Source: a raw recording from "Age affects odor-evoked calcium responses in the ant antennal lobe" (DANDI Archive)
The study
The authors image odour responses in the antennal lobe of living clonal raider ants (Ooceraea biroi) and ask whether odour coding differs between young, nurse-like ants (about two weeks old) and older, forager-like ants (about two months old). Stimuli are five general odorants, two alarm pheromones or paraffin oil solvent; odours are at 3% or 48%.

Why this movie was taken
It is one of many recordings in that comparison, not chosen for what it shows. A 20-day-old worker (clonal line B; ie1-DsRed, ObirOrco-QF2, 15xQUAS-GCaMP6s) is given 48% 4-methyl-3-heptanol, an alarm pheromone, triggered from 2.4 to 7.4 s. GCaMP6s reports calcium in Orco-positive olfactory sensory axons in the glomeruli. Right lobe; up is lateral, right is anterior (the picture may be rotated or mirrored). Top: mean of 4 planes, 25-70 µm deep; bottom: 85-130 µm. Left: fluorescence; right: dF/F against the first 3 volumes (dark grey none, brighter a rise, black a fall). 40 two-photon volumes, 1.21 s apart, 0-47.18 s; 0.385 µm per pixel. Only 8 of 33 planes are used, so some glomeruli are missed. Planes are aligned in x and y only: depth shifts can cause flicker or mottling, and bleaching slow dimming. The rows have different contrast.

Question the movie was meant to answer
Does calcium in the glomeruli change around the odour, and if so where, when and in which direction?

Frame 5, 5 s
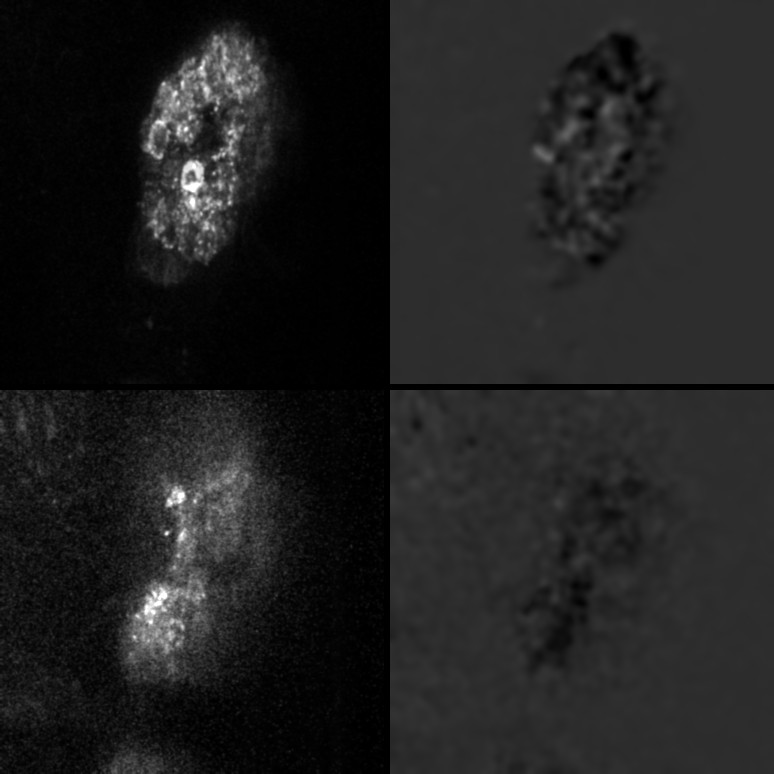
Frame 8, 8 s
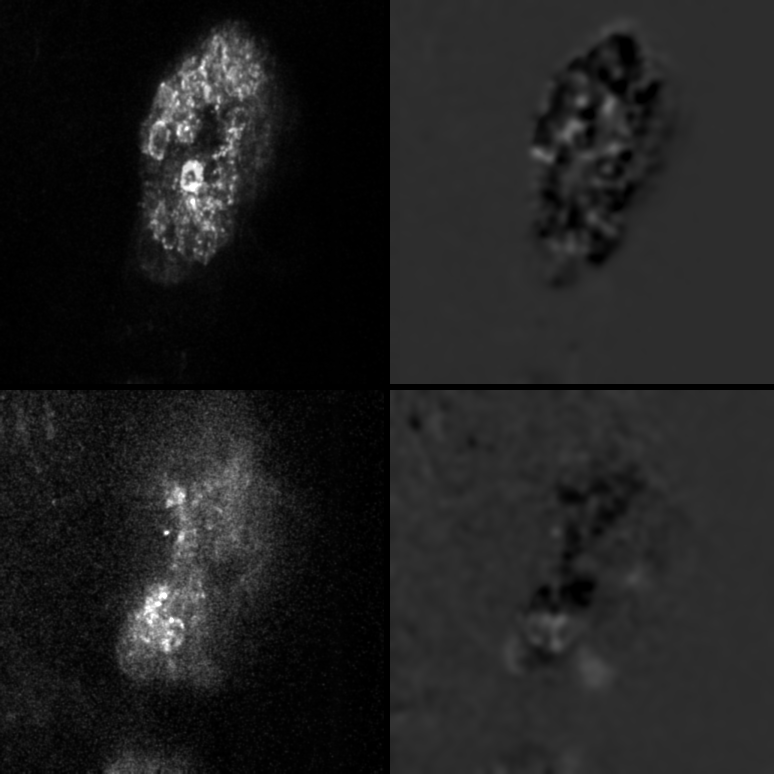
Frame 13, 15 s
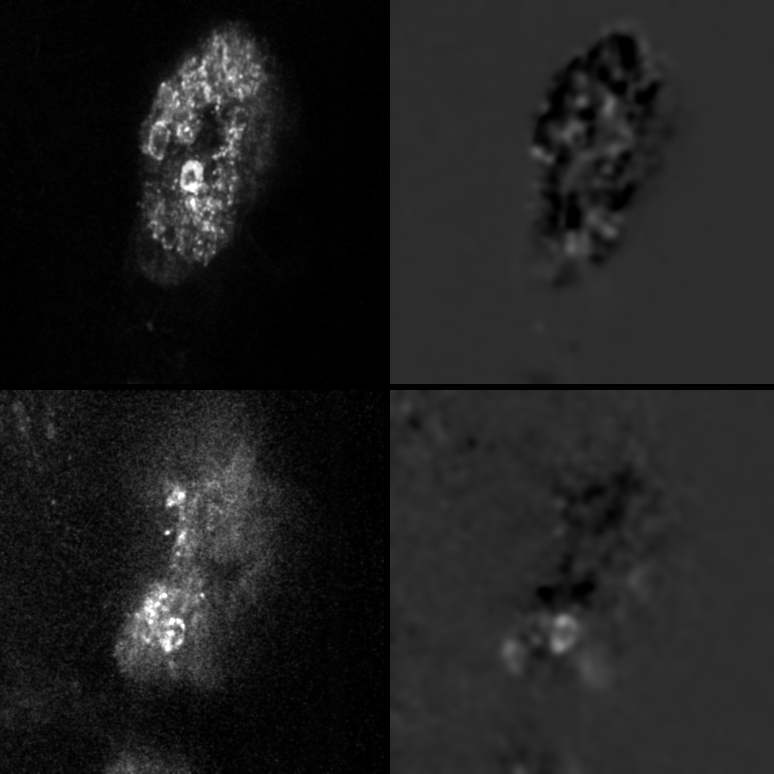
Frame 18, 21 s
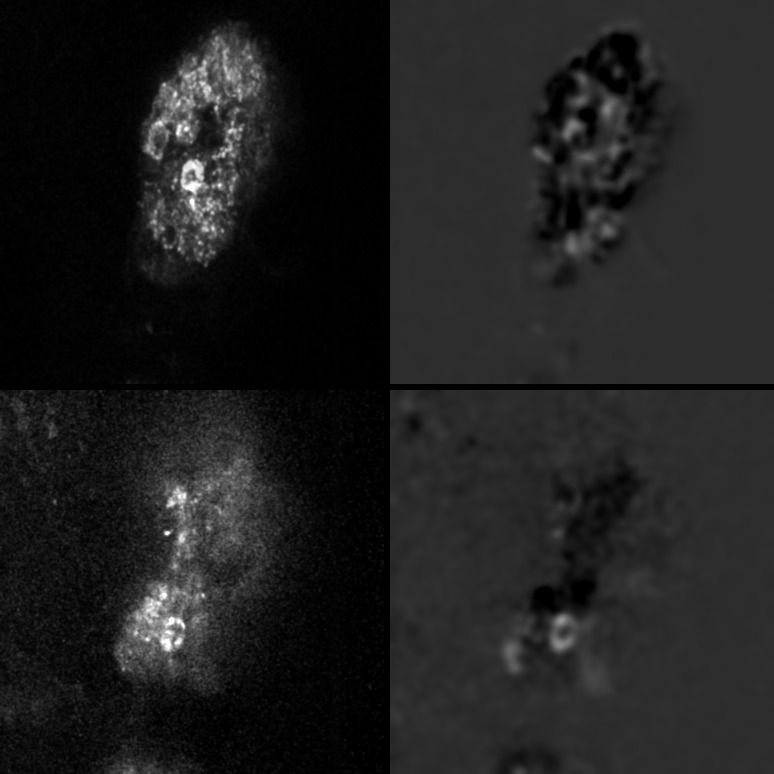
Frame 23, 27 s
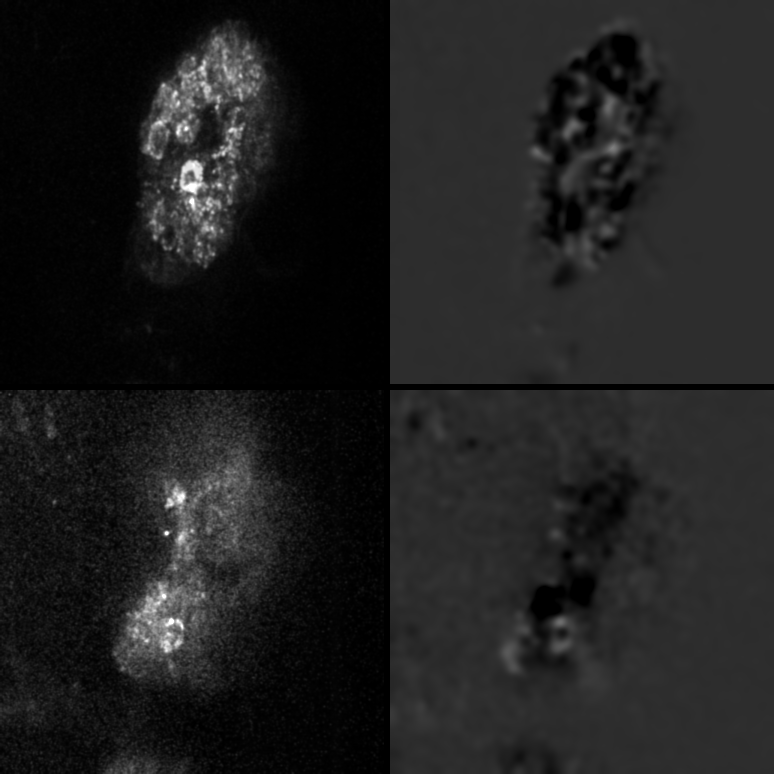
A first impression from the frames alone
One deep ring glomerulus probably serves as a shared input channel for both alarm pheromones. Seen: calcium in the sensory terminals rises along an outline already present at rest, forms a closed ring by 12-13 s (about 37% in the notes), and fades by about 27 s, while most of the sampled lobe shows no whole-glomerulus rise. The notes report the matching place rising by about 95% to 4-methyl-3-heptanone in the same ant and by 50-60% in another 4-methyl-3-heptanol trial. Inference: one receptor type, or two neighbouring types, may read both the alcohol and the ketone, so a strong dose would reach few glomeruli. The spread of amplitudes could reflect ligand preference, adaptation between trials or depth position. The match rests on position and shape.

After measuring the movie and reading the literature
One glomerulus answers both ant alarm scents
In one young clonal raider ant, the same ring-shaped cluster of smell-nerve endings brightened in three of three trials, two with one alarm scent and one with the other, which fits the broadly tuned "panic glomerulus" the authors have already described.

Tests first: solvent, full depth, a second ketone trial and cross-adaptation could not be run. The claim therefore rests on three trials of one ant.

Within that ant the observation is sound. In this movie a ring-shaped structure in the deep medial cluster, faint before the odour, brightens from frames 7-8 and peaks at +38% at 13 s. None of 600 random discs outside the responding sites, and none of 139 similarly bright discs, rises as much. The raw trace is back near baseline by frames 24-26, though +17% remains relative to the dimming lobe, and the ring had drifted down by 15% before it rose. Depth motion may thus alter amplitude; it is unlikely to create the response.

The ring rises in all three trials: two alcohol (+30%, +51% over frames 9-14) and one ketone (+130%, clipped). My first alignment used frames containing the response. Redone with pre-odour frames and the ring masked, it moved by at most one pixel. Ring patches then match at r=0.88 and r=0.79, the latter best with a 3,2 px offset. Averaging of four planes 15 µm apart could still merge two stacked glomeruli; I give that about 12%. Trace ketone in the alcohol is also not excluded.

The first reader missed other responders. A medial-edge site rises in three of three trials. A dim site beside the ring rises in two of two alcohol trials but not in the one ketone trial (+3%, at most +20% within 12 px, with a brief +22% at frame 7). This contrast argues against a shared mechanical cause, but a depth difference between trials could hide a ketone response. A lateral site failed in the alcohol repeat.

In other ants, two of two alcohol movies show a deep medial rise, one weak; identity was not established. One ethanol movie shows no ring. Sharing between the two pheromones was not tested outside this ant.

So 'one place responds to both pheromones' is supported here. 'One receptor, or two neighbouring types', ligand preference and adaptation are untested; axon calcium cannot name receptors.

The source paper already describes a 'panic glomerulus, broad' (PG_b) and a 'panic glomerulus, alcohol' (PG_a) that does not respond to 4-methyl-3-heptanone, and four further alarm-responsive glomeruli; its Figure 3 caption says traces are plotted. That the ring is PG_b and its neighbour PG_a is my inference, without the figures. Alcohol/ketone sharing also occurs in a carpenter ant and a honey bee receptor. What is left as new is one ant's worked example, so I score it low.

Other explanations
1. Two glomeruli stacked in depth, one per odour (about 12%). For: projection of four planes 15 um apart, more filled ketone response, 3,2 px offset, different onset. Against: same outline, r=0.79, landmarks agree without the ring. Not excluded.
2. Depth motion alone (about 2%). For: bottom-row texture correlation falls to 0.6-0.8 in this movie, pre-odour drift of the ring to -15%. Against: 0 of 139 similarly bright discs rises as much; 3 of 3 trials. It may still change amplitudes.
3. Solvent, airflow or valve (about 3%). Against: the authors checked each ant for a constant baseline with paraffin oil before continuing; the ethanol movie of another ant shows no ring. No solvent movie was available.
4. Trace ketone in the alcohol, or carry-over (about 7%). For: weaker, later alcohol response at a high dose. Against: >=99% alcohol, randomised order. Not excluded.
5. Amplitude difference from adaptation, depth or clipping rather than ligand preference: not separable with three trials of unknown order.

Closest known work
PMC11265976 (opened), the nearest: same line, ages, odours and data; already has a broad and an alcohol-only alarm glomerulus. Left as new: only the trial-level description of this ring in one ant.
PMC10334690, Hart et al. 2023, core glomerulus (tried, not in the open collection; contents not read): PMC11265976 attributes PG_b and PG_a to it.
PMC2841603 (passages opened): in Camponotus fellah a projection-neuron glomerulus is excited by both 2-hexanol and 2-heptanone. Same sharing of alcohol and ketone; different species, cells and odours.
PMC12848076 (passages opened): honey bee AmelOR109 responds to several ketones, including 2-heptanone, and to (Z)-3-hexen-1-ol. Receptor level, another species.
PMC9941220 (passages opened): clonal raider ant alarm pheromones; the search found no glomerular data.

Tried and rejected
First registration, which included response frames (replaced by pre-odour, ring-masked registration; same answer within 1 px). First random-disc null, which included the responding sites and so had an inflated p99 (replaced). Automatic ROI in 16036474, merged by lobe-wide brightening. Depth drift as sole cause. Repeated frames (none). Lateral site as a shared responder (not supported in the alcohol repeat). Matching spots across ants by position (judged unsafe). Last frames of the ketone movie (texture correlation collapses).

